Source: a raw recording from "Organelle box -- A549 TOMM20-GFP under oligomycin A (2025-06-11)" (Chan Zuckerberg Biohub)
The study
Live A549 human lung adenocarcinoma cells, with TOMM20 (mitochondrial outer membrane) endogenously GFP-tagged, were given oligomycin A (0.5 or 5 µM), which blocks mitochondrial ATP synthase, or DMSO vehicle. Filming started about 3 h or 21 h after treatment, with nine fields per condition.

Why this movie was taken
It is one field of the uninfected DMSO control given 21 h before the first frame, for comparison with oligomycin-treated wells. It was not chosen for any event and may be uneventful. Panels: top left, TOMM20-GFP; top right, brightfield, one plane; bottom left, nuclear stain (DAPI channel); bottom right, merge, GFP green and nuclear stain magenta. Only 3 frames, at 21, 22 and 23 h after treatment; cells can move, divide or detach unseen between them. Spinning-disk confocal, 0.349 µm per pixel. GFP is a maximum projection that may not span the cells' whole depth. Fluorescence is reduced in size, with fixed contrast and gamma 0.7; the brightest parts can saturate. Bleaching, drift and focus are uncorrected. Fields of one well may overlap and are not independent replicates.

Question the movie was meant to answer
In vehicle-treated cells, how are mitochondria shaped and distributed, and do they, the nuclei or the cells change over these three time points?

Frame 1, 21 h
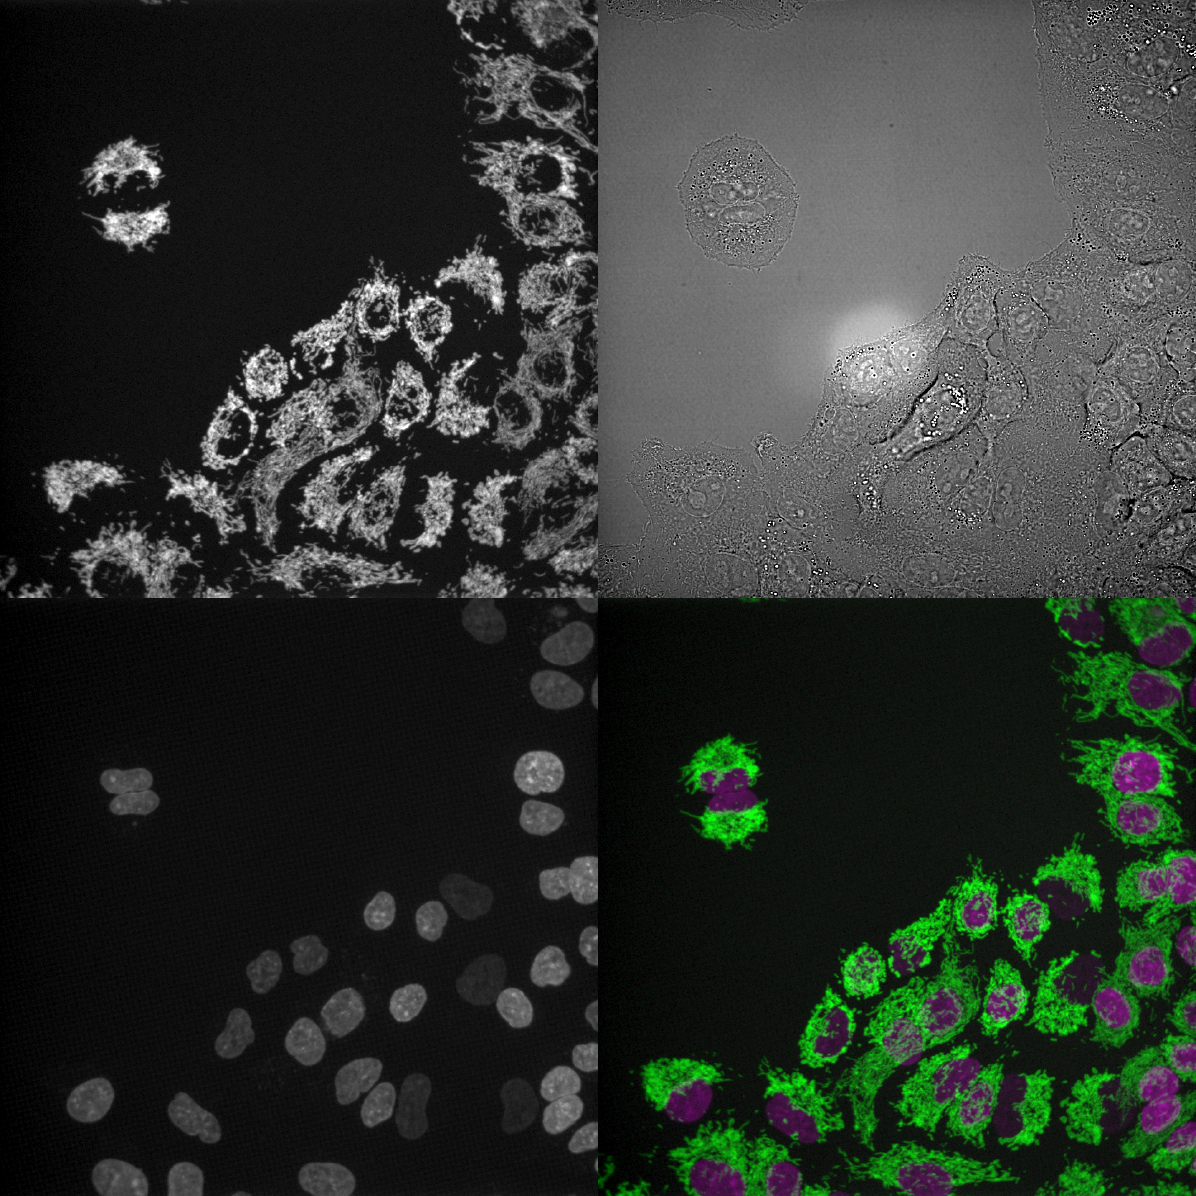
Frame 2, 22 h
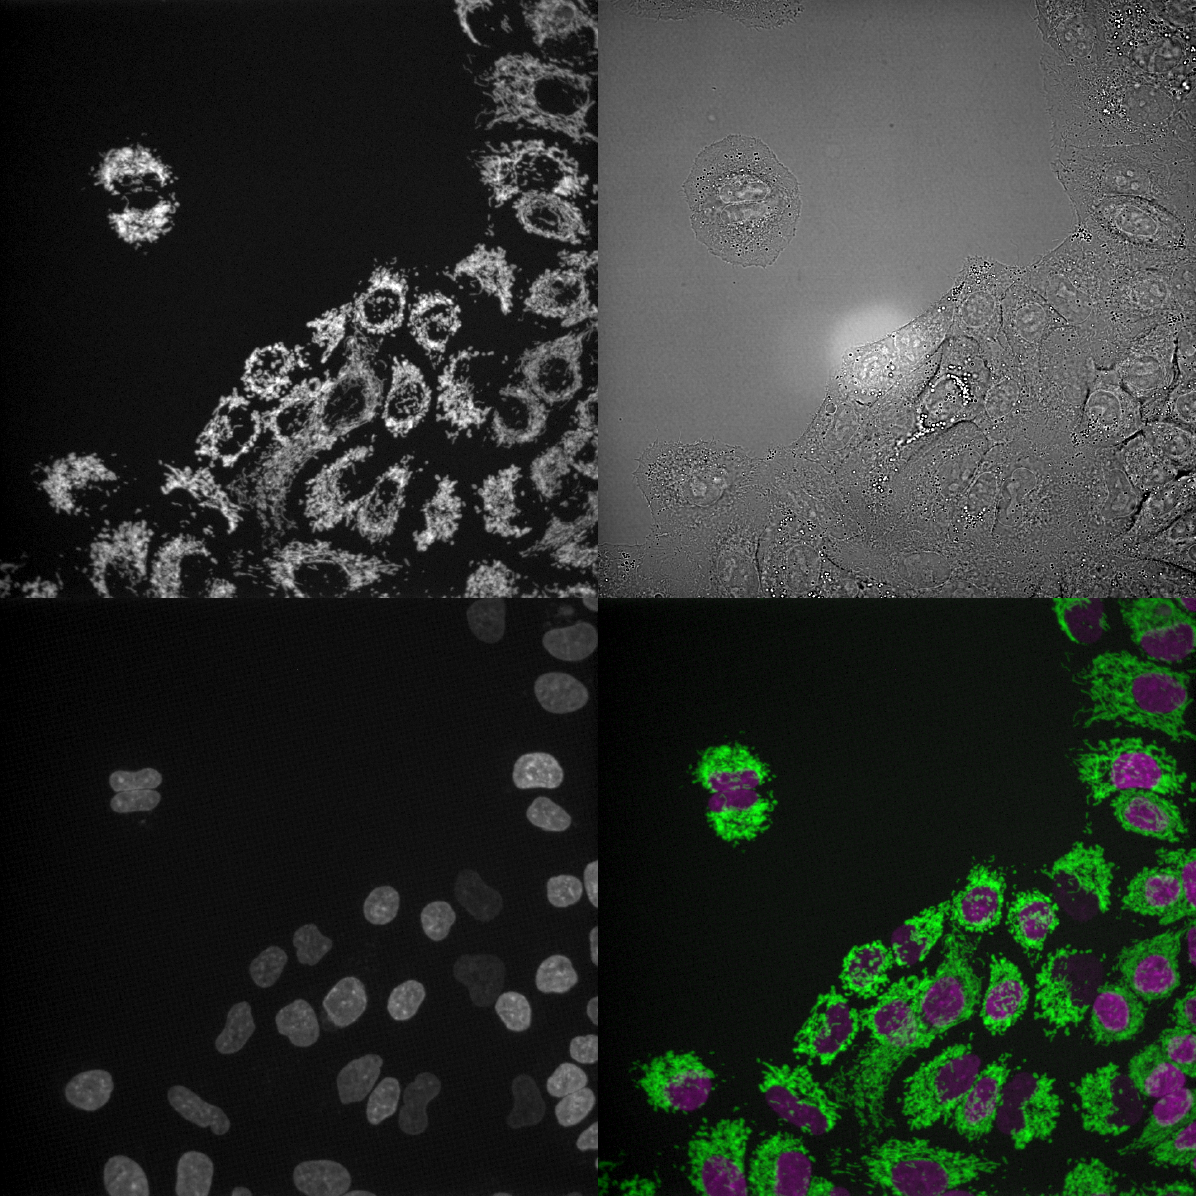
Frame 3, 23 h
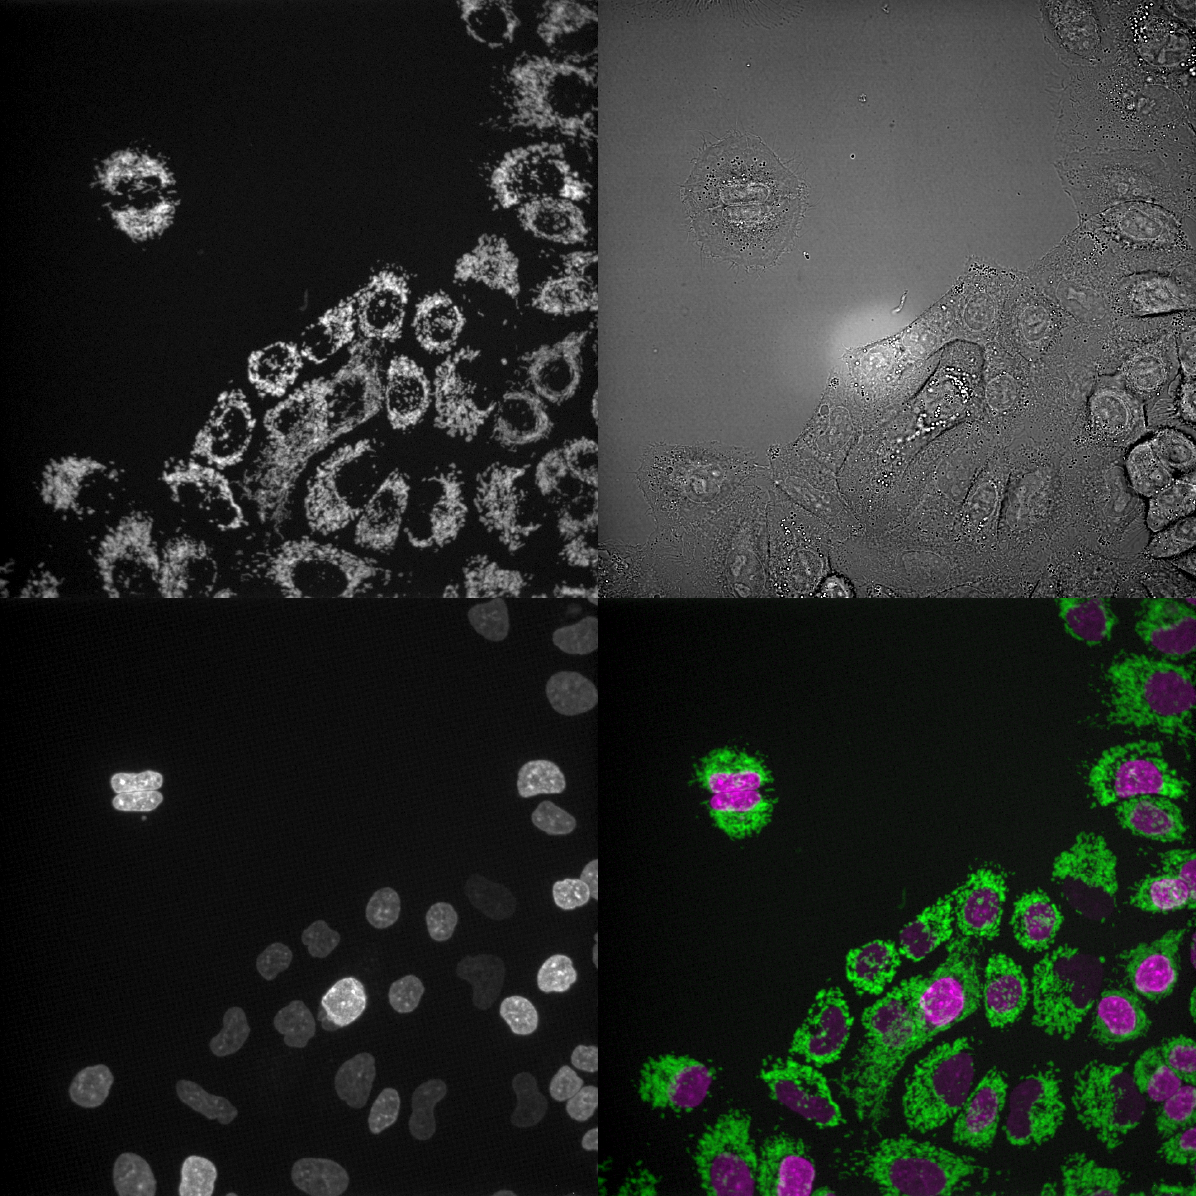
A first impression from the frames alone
A subset of interphase nuclei gains dye abruptly while neighbours stay the same or dim. Between 22 and 23 h some nuclei become up to about threefold brighter with little area change and no mitotic chromosomes, whereas adjacent nuclei do not. A lamp change would affect all nuclei, so the change is specific to cells. Reduced export through a pump such as ABCG2, or a leakier membrane, are both possible. The abrupt, patchy timing suggests a threshold, which is inference from three frames.

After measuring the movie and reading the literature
Some live-cell nuclei brighten while neighbours do not
In vehicle-treated lung cancer cells filmed hourly, 23 of 68 tracked nuclei in four fields of one well became 1.4 to 3.5 times brighter in nuclear dye during the last hour (none did in the hour before) while neighbours often stayed the same or dimmed; the cause was not tested.

The cause could not be tested: there is no efflux inhibitor, impermeant dye, z-stack, unlit field or dosing record. What follows separates what is seen from what is guessed.

Seen. In this vehicle-treated field none of 20 tracked nuclei gained over 1.4-fold dye from 21 to 22 h and five did from 22 to 23 h; another at the frame edge did too. Two tracks, the island and the elongated cell, tripled; the deep cells rose 1.5 to 1.8-fold. Integrated signal rose as well, and several neighbours dimmed. The island's two nuclei rose together. Across four fields of this well the count is 0 of 68, then 23 of 68 (12 above twofold), and it hardly depends on cut-off. One 3 h DMSO field showed 2 of 20. One 21 h oligomycin field showed 15 of 20 in either interval, starting earlier. The well and single-field comparisons are not independent replication.

Could the imaging make it? Lamp change and clipping cannot. The unstated depth or projection of the nuclear panel is the serious worry. In the three other DMSO 21 h fields gain tracks sharper nuclear rims, so cells becoming taller or moving in focus may contribute. In the main movie that correlation is absent and the two threefold tracks sharpened little.

Linked change. Brighteners usually gained brightfield contrast, as retracting or thickening cells do (22 of 23), and the link survives allowing for rim sharpness (partial 0.31, p=0.015). But 14 of 45 non-brighteners gained contrast too, one threefold cell did not, and the link is not significant in main alone.

Guessed. The likeliest cause is stress-linked failure of dye efflux or greater influx in some cells. A549 cells expel Hoechst through ABCG2 and vary in doing so (PMC5113006), and live Hoechst imaging suffers from efflux and phototoxicity. The dye here is unnamed, and light stress has no control.

The first reader was right about cell specificity and fair in naming both pump and leak. The threshold is not supported: a skewed single distribution fits as well as two groups, two groups lose after centring fields, and later brighteners had already crept up 6%.

What is left as new is modest: watching individual nuclei gain signal within an hour, beside unchanged neighbours and without inhibitor. The useful lesson is a caution, that nuclear intensity in these movies should not be read as DNA content.

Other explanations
1. Membrane leak or early death alone: about 15%. For: contrast gain, retraction. Against: area near that of the others (0.88-0.95), island stays spread, no pyknosis. Untested without an impermeant dye.
2. Change in cell height or focus within the imaged depth: about 15% as the main cause, and likely a contributor outside main. For: rim sharpening correlates with gain, also after allowing for brightfield. Against: in main the correlation is absent (0.125), the threefold tracks sharpened little or not at all (rim ratio 1.03, 0.98), integrated signal tripled, rims at 22 h were similar to others (0.230 vs 0.236, p=0.16), and GFP near main brighteners fell more, not less (0.71x vs 0.85x). The nuclear panel's projection is not stated, so it cannot be excluded.
3. Dye re-added, with cell-specific uptake: about 10%. Not excluded; no dosing record. A uniform rise is refuted in main (median 1.05, 3/20 dimmed).
4. Lamp, exposure or camera: refuted as sole cause, since neighbours and background do not follow.
5. Replication or mitosis: cannot explain threefold in 1 h; no mitotic figures in the brighteners viewed. Up to twofold gains are unlikely to be replication in one hour but were not tested.
6. Clipping or segmentation: 41 clipped pixels in main; half-maximum masks agree. In the oligomycin field 5/20 nuclei clip over 1%, so its gains are underestimates.

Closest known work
Nearest: PMC5113006 (opened, keyword passages): A549, Hoechst 33342, ABCG2 blocked by fumitremorgin C; 18-20% side population, dynamic membership, a responsive subgroup in simulation. Same: cell line, probably dye type, heterogeneity. Differs: flow cytometry and modelling; no individual cell followed. LEFT AS NEW: only that individual attached A549 nuclei were seen to gain signal within one hour, without inhibitor, beside unchanged neighbours. 
PMC6123973 (opened): live Hoechst microscopy; fluctuations from variable efflux, marginal in H322; advises inhibitors, warns of phototoxicity.
PMC11468280 (opened): low-dose Hoechst at 4x; cannot exclude phototoxicity at higher resolution; no jumps in passages read.
PMC3599614 (opened): Hoechst with propidium iodide in neurons over 6 h; no pre-death brightening in passages read.
PMC5097359 (opened): ABC-transporter efflux in C6 glioma; passages read do not test oligomycin.
PMC1971566, PMC2247179, PMC5381900: abstracts only.

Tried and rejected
Two-state threshold: not supported once skewed single distributions and field differences are allowed, contrary to my first reading. In pooled DMSO 21 h fields brightness at 22 h, nuclear area at 22 h, and displacement did not predict gain (0.07, -0.05, -0.11). GFP loss with brightening: suggestive in main, not pooled (-0.20, p=0.11); GFP in the earlier hour went weakly the other way (0.26, p=0.036). In the DMSO 3 h field larger nuclei gained more (0.81), unlike at 21 h. Touching nuclei gave 0-3 pairs per field, too few; the one main pair tested automatically was not concordant beyond chance (p=0.45). Overlap between fields was not tested. The 0.5 µM and 3 h oligomycin fields were not opened (limit of five).

